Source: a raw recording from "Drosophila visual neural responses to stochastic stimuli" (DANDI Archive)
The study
The authors image motion-detection neurons in the optic lobe of living Drosophila by two-photon microscopy during visual stimulation. They alter ion channel expression in single cell types to ask how the timing of excitatory and inhibitory inputs sets the speed tuning of the direction-selective cells T4 (light edges) and T5 (dark edges).

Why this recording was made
It is one of many from flies of different genotypes. This female is labelled T4T5_GC6f_TNT, apparently a genetic control with the tetanus toxin transgene but no target cell type. T4 and T5 express GCaMP6f, which brightens as calcium rises. Left panel: fluorescence. Right panel: change from baseline (dF/F against each pixel's 25th percentile in the clip; black -36.3%, white +321.4%). The clip covers 0-59.69 s in 195 frames, each averaging 4 raw frames (780 of 12762) with light smoothing; times assume 13 Hz, although a file header says 3 Hz. Brief events are blurred. What was shown during the clip is not stored; stripes or uniform flicker are probably stray stimulus light. Frames appear already motion-corrected, so black margins, jumps and edge signals may be artefacts. No bleaching correction; scale not recorded; orientation may be rotated or mirrored. The clip was not chosen for its content and may be uneventful.

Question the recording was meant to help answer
How do T4 and T5 calcium signals behave during visual stimulation in a control fly, for comparison with manipulated flies?

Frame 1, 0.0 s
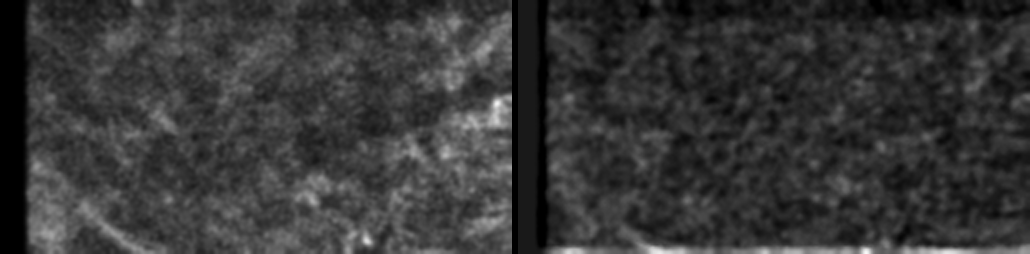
T4 and T5 are the fly's first direction-selective neurons in the motion pathway. From other work, T4 dendrites in the medulla's layer 10 detect moving light edges and T5 dendrites in the lobula's first layer detect dark ones, and both send axons to four lobula plate layers, each tuned to one direction. Each cell compares excitatory and inhibitory inputs from neighbouring points in visual space. These arrive with different delays, so motion in the preferred direction depolarizes the cell and opens calcium channels, while opposite motion is suppressed. The study asks how those delays set the preferred speed. In this fly the tetanus toxin transgene, which would block transmitter release, apparently has no target cell type, so the circuit should be intact.

No group of T4/T5 neurites stands out yet. GCaMP6f fluorescence sits somewhat above each point's quiet level (dF/F about 0.2-0.3), but evenly across the field, so stray stimulus light, indicator not yet bleached, or a weak tonic calcium level could all explain it. Brighter patches along one side, and a thin curved process or tissue border in a corner, probably reflect denser arbors or more indicator, because dF/F there is not clearly higher than around them. The bright dF/F strip along the edge is probably a motion-correction artefact. I cannot assign lobula plate layers from this frame.

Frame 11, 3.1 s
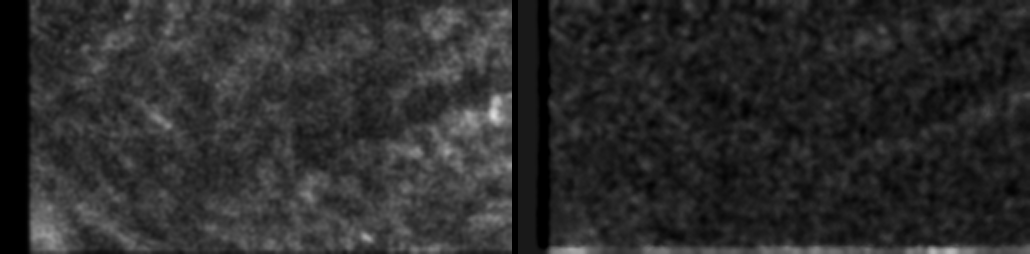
A small cluster of T4/T5 neurites goes through one calcium transient and recovers, on top of a brief diffuse rise across the whole field. At 0.3 s a faint, elongated patch brightens to a dF/F of about 0.8. By 0.9 s it has faded and a stronger, compact group of spots beside it has lit up. Nearby landmarks barely move, so tissue displacement does not explain the switch. The second group holds a dF/F near 1.1-1.2 until about 2.2 s, falls to about 0.7 at 2.5 s and is close to baseline at 3.1 s. Meanwhile the diffuse fluorescence climbs by about 15% to 0.6 s and then sinks below its starting level. It is spread almost evenly over bright and dim tissue, so stray stimulus light or early indicator bleaching may contribute as much as calcium.

GCaMP6f generally decays within a few hundred milliseconds, so the cluster's plateau suggests sustained or repeated depolarization rather than one brief calcium influx. The decline probably reflects calcium extrusion once the drive ended. Because T4/T5 arbors are retinotopic, a stimulus in a small part of visual space could recruit neighbouring cells in turn; its onset may also have caused the diffuse rise. Without the stimulus record I cannot infer direction or speed preference, or separate T4 from T5.

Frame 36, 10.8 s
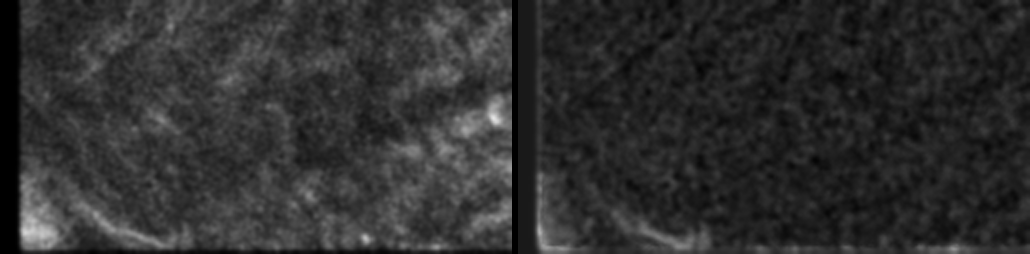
Most of the T4/T5 population stays near its calcium baseline: the cluster that responded earlier does not light up again, and dF/F across the main neuropil remains fine speckle with no compact transient.

The one clear change is at the corner, where the thin curved process or tissue border brightens between 10.5 and 10.8 s, together with the patch beside it; its dF/F roughly doubles to about 0.55. A shift of the brain in depth could bring this structure into focus, and in living flies muscle contractions and gut movements commonly do this. Here, though, the rest of the tissue lines up with its resting image at 10.8 s as closely as at any time, with no sideways shift. Calcium entry into neurites along the border is therefore at least as likely as refocusing. What happens next in the neighbouring arbors should separate the two: a drive passing through a retinotopic map would recruit them in turn, whereas refocusing should affect the whole field together.

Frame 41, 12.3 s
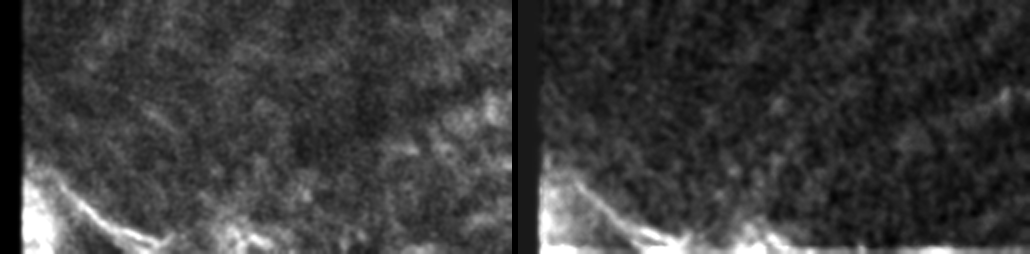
A calcium response now seems to be entering the T4/T5 neuropil from the corner, while most of the neuropil stays near baseline. A second thin process, roughly parallel to the curved border, brightens at 11.7-12.0 s (dF/F about 0.8) and has largely faded by 12.3 s. The border peaks at 12.0 s, the corner patch at 12.3 s, and at 12.3 s a new group of bright spots lights up beyond the border's end. Neighbouring structures thus brighten one after another, within a fraction of a second, and in order along the edge of the tissue. That is what adjacent points of a retinotopic map would do as a moving edge depolarized them in turn.

The brain also shifts while this happens: at 11.7-12.0 s the whole image matches its resting view less well and the arbors on the opposite side soften. Refocusing may therefore add to the thin process and the border. It does not easily explain staggered peaks, nor spots appearing at 12.3 s as the tissue begins to return to its resting position. Whether the spots persist or hand over to their neighbours once the tissue settles is the test.

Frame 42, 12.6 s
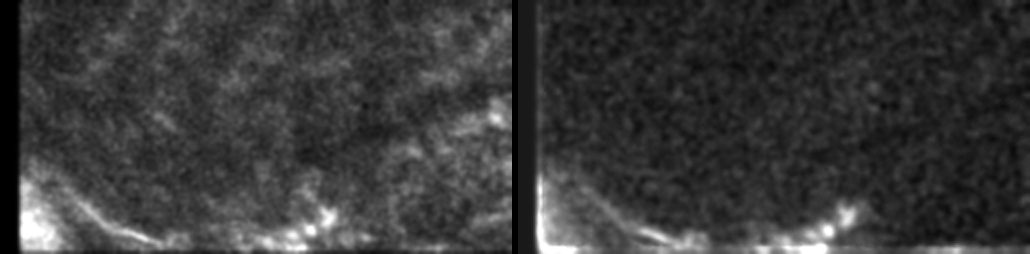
Calcium entry moves on to the next T4/T5 neurites: a beaded row, possibly cell bodies in places, brightens beyond the group seen at 12.3 s, while most of the neuropil stays near baseline. The earlier spots fade as this row appears, ending in a compact, forked cluster where dF/F was near baseline 0.3 s before. Behind it, the border and corner patch are already losing signal, as expected if calcium there is being extruded and GCaMP6f is releasing it.

The tissue is back in register with its resting image at this moment, and the streak and opposite arbors lie close to where they were before the disturbance. An oblique bright layer drifting through the focal plane is therefore a poor explanation, although a small change in depth cannot be excluded. Neighbouring retinotopic neurites being depolarized in turn, as by a moving edge, fits better. In T4 and T5 both light and dark edges can do this, and one passage does not show direction selectivity.

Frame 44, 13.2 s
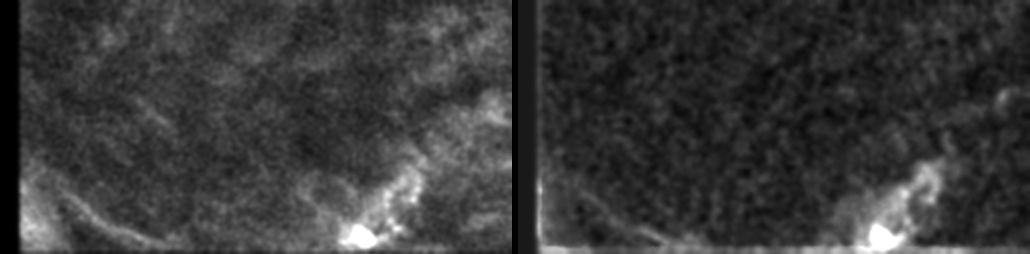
Calcium entry keeps passing through neighbouring T4/T5 neurites. The forked cluster weakens at 12.9 s as a very bright, compact spot appears just beyond it. By 13.2 s that spot persists with a small shift, the earlier beads have largely faded, and a branched band lights up from it toward the opposite arbors, where one small loop also shows a weak dF/F rise. The streak and opposite arbors stay close to their earlier positions, so sideways displacement cannot account for this advance, and the ordered handover from one group to the next is hard to produce by a change in depth.

The border and corner patch, where the sequence began, continue their smooth decline, consistent with calcium being extruded behind the front. In a retinotopic map, a moving edge would depolarize adjacent cells in turn like this. A spontaneous wave could look similar, and one passage cannot establish direction selectivity or separate T4 from T5.

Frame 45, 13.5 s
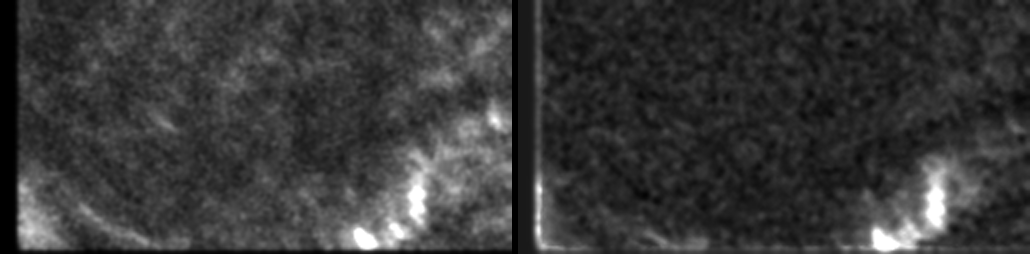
The calcium signal keeps advancing through neighbouring T4/T5 neurites and is now concentrated at its leading side. The far limb of the branched band seen at 13.2 s has become a short, intense column of beads within 0.3 s, while the side facing the earlier spot has largely faded. The very bright spot persists at the field edge, with a smaller bead between it and the column. The beads could be boutons or varicosities where calcium channels are dense, but cell bodies or overlapping neurites could look the same.

The streak and opposite arbors shift together slightly, so part of the repositioning is tissue movement. That shift is too small and uniform to explain one limb brightening as its neighbour dims, but a change in depth still could. The weak dF/F in the small loop has faded, so I would not count it as the front reaching those arbors. Most of the neuropil stays near baseline, so whatever the drive is, it remains local.

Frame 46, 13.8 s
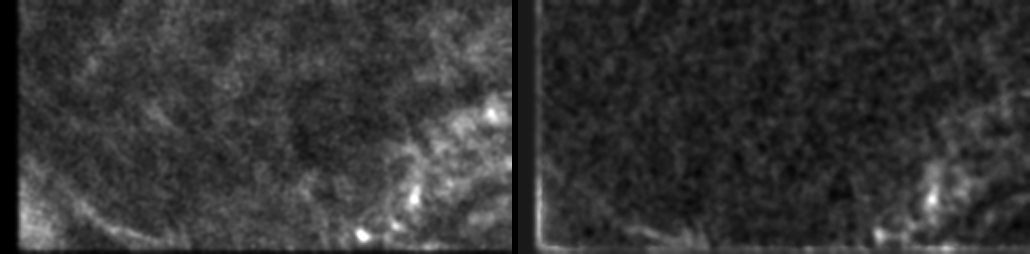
The calcium front reaches the far T4/T5 arbors as it leaves the neurites behind. The edge spot, brightest at 12.9-13.2 s, had already begun to fall by 13.5 s while the column was still rising; now both lose signal, the spot to less than half of its 13.5 s level and the column by almost half, leaving one bright bead with a faint tail. At the same moment a weak, diffuse dF/F rise spreads from the column along the opposite arbors to their far end, where it reaches about 0.4. The older site thus fades before the newer one, as expected when cells are recruited in turn. A drop this large in 0.3 s is compatible with calcium being extruded and GCaMP6f releasing it once depolarization ends.

The far arbors respond much less strongly than the column. Perhaps fewer of them lie in this focal plane, or this row contains cells that do not prefer the present motion; from other work, each lobula plate layer receives T4 and T5 cells tuned to one direction (PMC5582866). The curved border sharpens slightly as the streak softens, so a small change in depth may contribute, but it does not explain the order.

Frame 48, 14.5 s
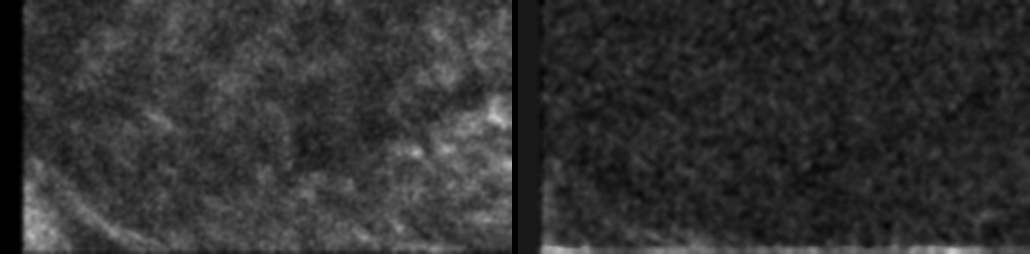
The T4/T5 neurites return to their calcium baseline, ending a passage that took about 2 s from the thin process near the border, at 11.7 s, to the far end of the opposite arbors at 13.8 s. The beaded column falls to a faint smudge by 14.2 s and is indistinguishable from the speckle at 14.5 s, as is the weak dF/F in the far arbors. The column's signal roughly halves in 0.3 s and is down to a fifth in 0.6 s, a pace GCaMP6f can follow if depolarization has stopped and calcium is being extruded.

The larger bright arbors remain visible as the beads vanish, so the tissue has not left view. The edge spot stays visible in fluorescence at 14.2 s although its dF/F is already low, which suggests a structure with appreciable resting signal. In another control fly recorded with the same frame count, a front crosses the T4/T5 arbors at 11.4-13.5 s, just as stray light on the detector rises. That coincidence makes a moving light edge on the screen, and so mainly T4, the likeliest drive here too, although this fly's stimulus record is missing.

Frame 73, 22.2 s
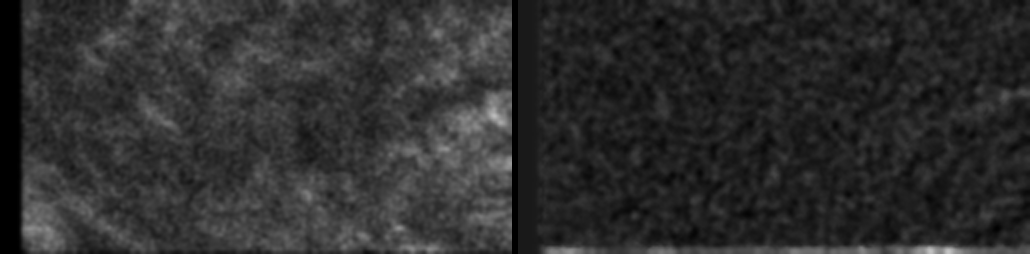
The brain shifts and then largely returns, while T4/T5 shows no compact calcium transient like the earlier ones in the moments sampled. At 15.7 s the curved border almost leaves view, the streak is lost and the opposite arbors stand out more sharply. The border and streak recover gradually, both being recognisable again by 19.7 s. Coarse dF/F texture spans the field at 15.7 and 16.9 s, then subsides as the tissue settles, so it probably reflects misalignment with the resting image rather than widespread calcium entry. A body movement such as a muscle contraction could cause this.

At 20.9 s a weak dF/F band follows the opposite arbors' edge along the dark gap, fading but not gone by 22.2 s. These arbors blur at the same time, so displacement is likelier than depolarization.

This shift produced diffuse texture, not intense beads, which slightly favours real calcium entry in the 12.3-14.5 s episode. However, the border moved the other way here, so different structures may have crossed the plane.

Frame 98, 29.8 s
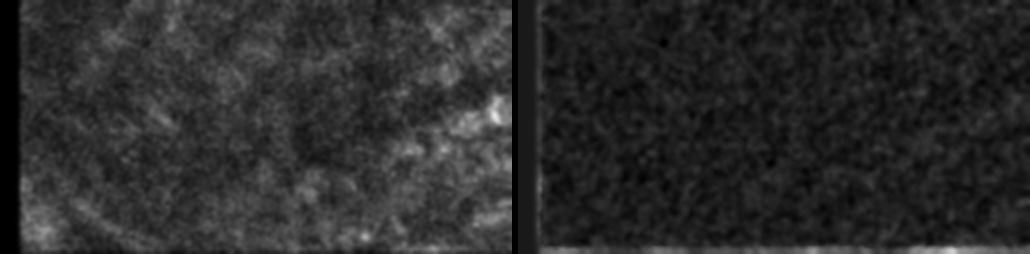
A second, weaker calcium front crosses the T4/T5 arbors between 23.7 and 25.5 s, moving the same way as the first. A band inside the border brightens at 23.7 s and peaks as a patch at 24.0 s (dF/F about 0.5). The neurites beyond it follow at 24.3 s, the row's middle very weakly at 24.6 s, the edge spot at 24.9 s and the column beside the opposite arbors at 25.5 s, each fading as the next brightens. By 25.8 s all are back near baseline. The tissue is displaced at 23.7-24.0 s but back in register from 24.3 s, so movement cannot carry the later steps.

The edge spot and column that responded in the first passage respond again, at about a fifth of the strength, whereas the border and corner patch stay silent. Afterwards, diffuse fluorescence settles about 7% lower. In another control fly a front also crosses at 24-25.5 s, again in the direction of its own first one, while stray stimulus light is falling. A dark edge following a light one in the same direction would explain this, with T5 then carrying most of the response. That identity remains an inference. From 26 to 29.8 s the population is quiet.

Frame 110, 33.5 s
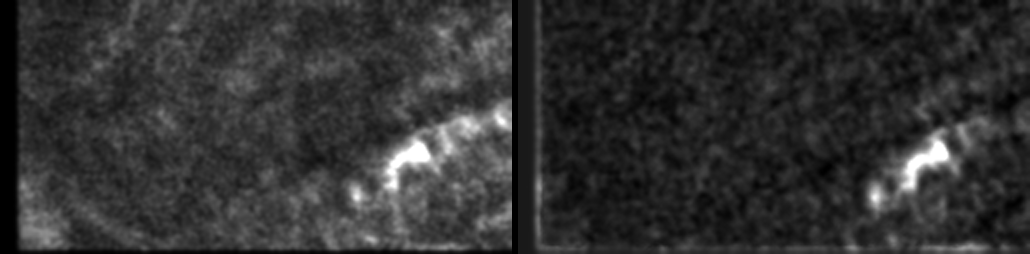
A strong calcium front enters the T4/T5 row from its far end, the end where the first front finished. At 32.9 s the opposite arbors are close to baseline. At 33.2 s the arbors farthest along, beside the dark gap, brighten (dF/F about 0.5), and by 33.5 s the drive has reached the middle of the row, where a curved, branching band and a separate spot at its end become intensely bright (dF/F about 2). The far arbors are already a little dimmer. The rest of the neuropil stays near baseline, so the drive is local.

Between 31.1 and 32.3 s these arbors blurred as the brain moved, yet dF/F rose only to faint lines, so displacement of that kind does not explain this signal. The front also travels opposite to those at 11.7-13.8 and 23.7-25.5 s. The arbors now most active barely responded then, while the column dominant at 13.5 s responds only modestly now. Opposite motion recruiting a different row is what direction-selective cells in neighbouring lobula plate layers would produce. At the same clip time a front in another control fly is also reversed, so I think a moving edge is more likely than spontaneous activity.

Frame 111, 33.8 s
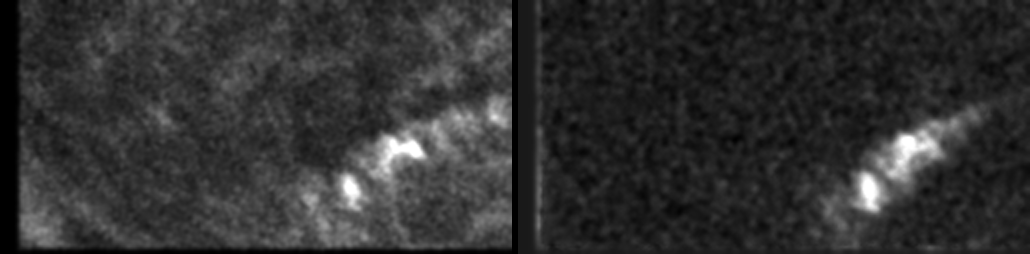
Calcium entry moves a further step along the T4/T5 row. The far arbors, first to respond at 33.2 s, have nearly recovered, the intense band is past its peak, and the separate spot at its end strengthens and enlarges, with faint new signal beyond it. The band has also given up its maximum at the far end and is now brightest partway toward the spot. Cells behind are probably already extruding calcium while those nearer the spot are still filling, as a moving edge would cause in a retinotopic map.

The streak and band shift slightly together, and the band's outline blurs, so movement or a small change in depth contributes. A common shift should not dim the band while enlarging the spot, and this is the third position in order along the row. Elsewhere T4/T5 calcium stays near baseline, so the response remains local. Each point stays bright for only about 0.6 s, much shorter than the first cluster's plateau near the start of the clip, which fits an edge crossing each cell's small receptive field.

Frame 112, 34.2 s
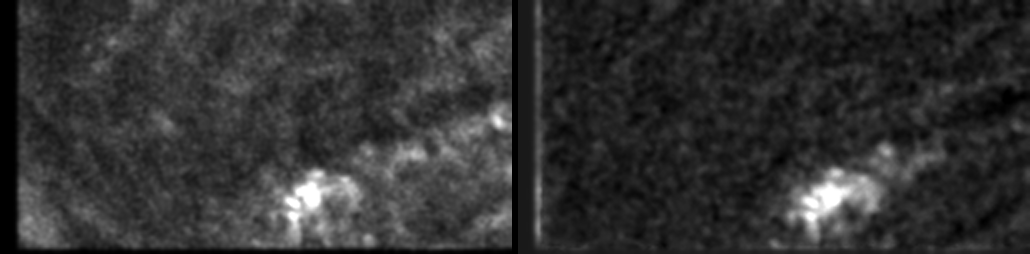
Calcium entry passes to the next group of T4/T5 neurites along the row. The intense band of 33.8 s has dropped to faint remnants. The spot, then at its peak, is replaced by a dimmer arc, and a compact, beaded cluster is strongly active just beyond it (dF/F about 1.8), where only faint signal had appeared. Neurites behind are probably extruding calcium while those ahead are still filling, as a moving edge would cause in a retinotopic map.

The streak and opposite arbors shift together by much less than the active zone advances, so sideways displacement does not explain it, and a tilted layer crossing the focal plane would have to reproduce the same ordered path. The front heads away from the opposite arbors, the reverse of the passages at 11.7-13.8 and 23.7-25.5 s. The beaded cluster also responded only weakly in those. Stronger responses of a given arbor to one direction are what direction selectivity predicts, but without the stimulus record, and with no more than two passages each way in view, I would call this suggestive.

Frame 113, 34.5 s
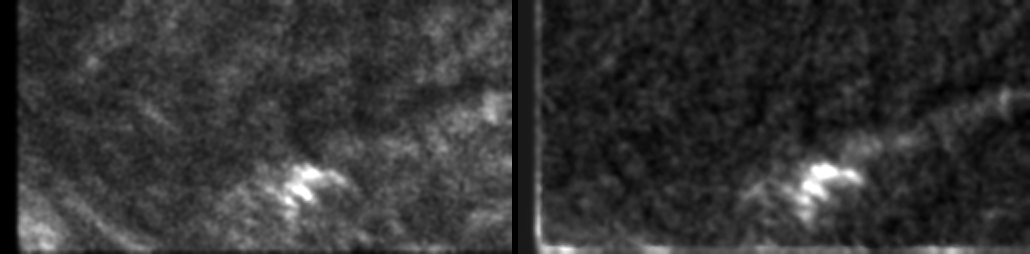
The T4/T5 cluster that filled with calcium at 34.2 s stays strongly active while the leading side of the front moves on. Its peak lies in nearly the same place, but its broad bright mass resolves into separate beads and short strokes, probably varicosities or neighbouring terminals, as calcium falls in weaker neurites between them or as focus sharpens. The diffuse arc behind narrows to a small bead with a tail, consistent with extrusion there. Ahead, faint branches begin to fill (dF/F from about 0.1 to 0.25), and the curved border and corner patch rise for the first time in this passage.

The border and corner are where the first front began, so their rise at the end of the reversed path fits a drive sweeping the same retinotopic strip the other way. The tissue does shift here: the streak and border sharpen, and a thin dF/F line returns along the opposite arbors' edge, as in the earlier displacement at 20.9 s. I would not read that line as renewed calcium entry, and refocusing may add to the border's rise.

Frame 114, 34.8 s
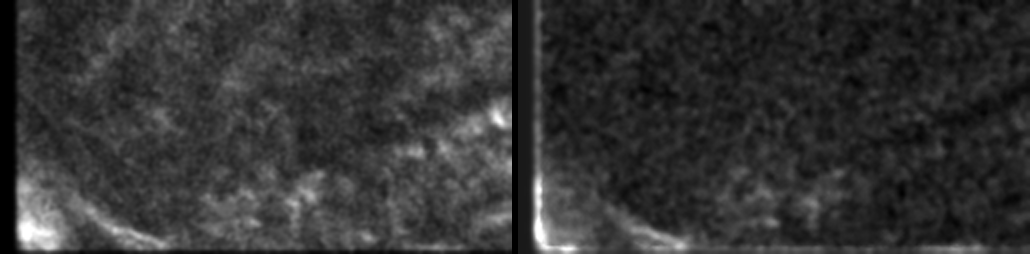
The calcium front reaches the end of the row: as the T4/T5 cluster loses most of its signal, a broad weak patch fills ahead of it (dF/F about 0.5), and the curved border and corner patch reach their peak (about 0.9). They light up last here and among the first in the passage that began at 11.7 s, the mirror-image order expected when the same retinotopic strip is swept in opposite directions. I therefore read the border as containing active neurites rather than merely coming into focus. At comparable displacements of the tissue, such as 31.7 s, neither structure brightens, and at this moment the tissue is well aligned with its resting image.

The cluster falls to about a quarter in one 0.3 s step, somewhat faster than the column did after 13.5 s. A small change in depth may have helped, since the streak softens and the opposite arbors sharpen into spots and lose their thin dF/F line. The border and corner stayed dark in the weaker passage at 23.7-25.5 s, so they seem to respond only in the strong passages, perhaps because they belong to cells driven by light edges.

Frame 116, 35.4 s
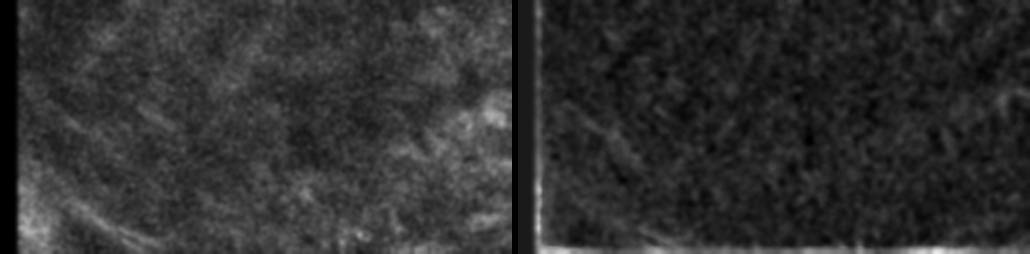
The T4/T5 passage ends at the edge of the tissue, about 2.2 s after it entered the far arbors. The cluster's last faint patches merge into the speckle at 35.1 s, and the border and corner patch decay over the following frames (border dF/F 0.9, 0.7 and 0.5 at 34.8, 35.1 and 35.4 s), a gradual fall that fits calcium extrusion better than a structure slipping out of focus. The streak visible during the strong response is back by 35.4 s while the cluster stays dark, so the drive has passed and the neurites have recovered.

At 35.4 s the thin process parallel to the border brightens to about 0.3. It lies where the process of 11.7-12.0 s lay, and it lights up last now, whereas it was near the start of the sequence then. The mirrored order supports a neurite responding in turn, at the end of the swept strip. The opposite arbors soften at the same moment, so a small displacement may add to it.

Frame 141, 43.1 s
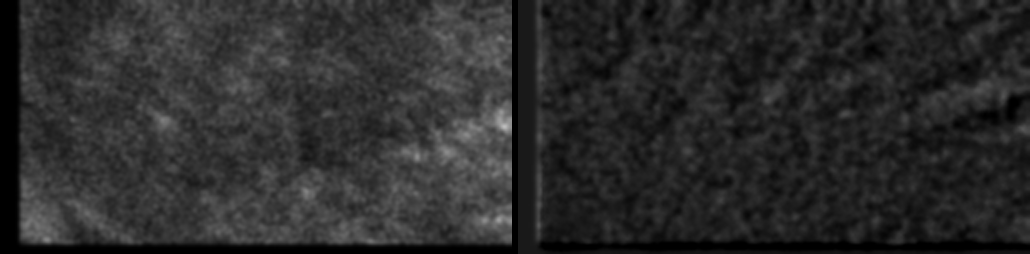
T4/T5 stay near their calcium baseline, with no compact transient after the thin process fades by about 36.3 s. The row that responded at 33.2-34.8 s does not light up again, which suggests these cells receive little effective drive. From other work, T4 and T5 are fairly quiet without preferred-direction motion. Diffuse fluorescence is about 5% higher than before that passage, as it also was between the passages at 11.7 and 23.7 s. In other control flies stray stimulus light is high at this stage of the clip, so a bright, unmoving screen would explain both the raised level and the silence.

The brain keeps moving. The opposite arbors are crisp at 36.6, 39.4 and 41.8 s but softer at 37.8, 40.6 and 43.1 s, as if the tissue repeatedly shifts in depth; I would not call this rhythmic. Weak dF/F bands accompany the softer views. By 43.1 s a faint rise lies directly beside a dip along these arbors, the pairing expected when a bright structure shifts against its baseline image, so I would not read it as calcium entry.

These refocusing episodes produce no intense beads and no brightening of the border, which favours real calcium entry in the passages at 11.7-13.8 and 33.2-35.4 s.

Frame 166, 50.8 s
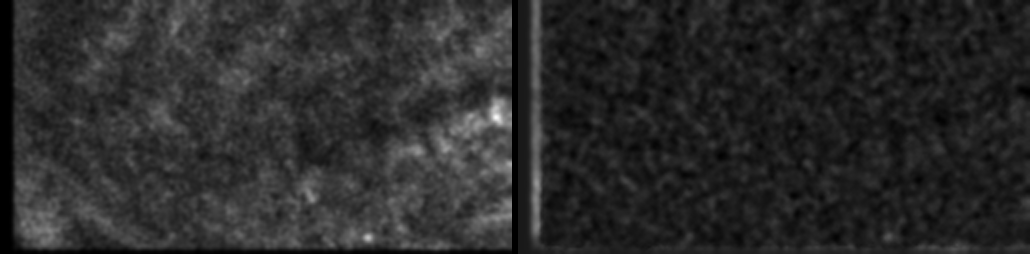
A fourth calcium front crosses the T4/T5 arbors between 45.5 and 47.7 s, weak but in order, and in the same direction as the one at 33.2-35.4 s. Spots and a branch at the far end of the opposite arbors brighten at 45.5 s (dF/F about 0.4). The arbors partway along follow at 46.2 s, the row's middle at 46.5-46.8 s as a loose patch, the neurites near the border at 47.1 s, and a patch inside the border at 47.4 s (about 0.5), each dimming as the next rises. The tissue is well aligned during most of the early steps, though it shifts from 47.1 s.

The arbors that led the strong passage at 33.5 s respond again, at about an eighth of the strength, while the border and corner patch stay silent. That pairing, a strong passage followed about 12 s later by a weaker one the same way, repeats the sequence at 11.7 and 23.7 s, and diffuse fluorescence again drops afterwards. A light edge followed by a dark edge, driving first T4 and then T5, would explain it.

A thin process inside the border brightens at 46.8-47.1 s as the front arrives, and remains faintly visible to 49.5 s. It lies nearer the row than the process of 11.7-12.0 and 35.4 s, so it is probably a different neurite. By 50.8 s nearly everything is at baseline.

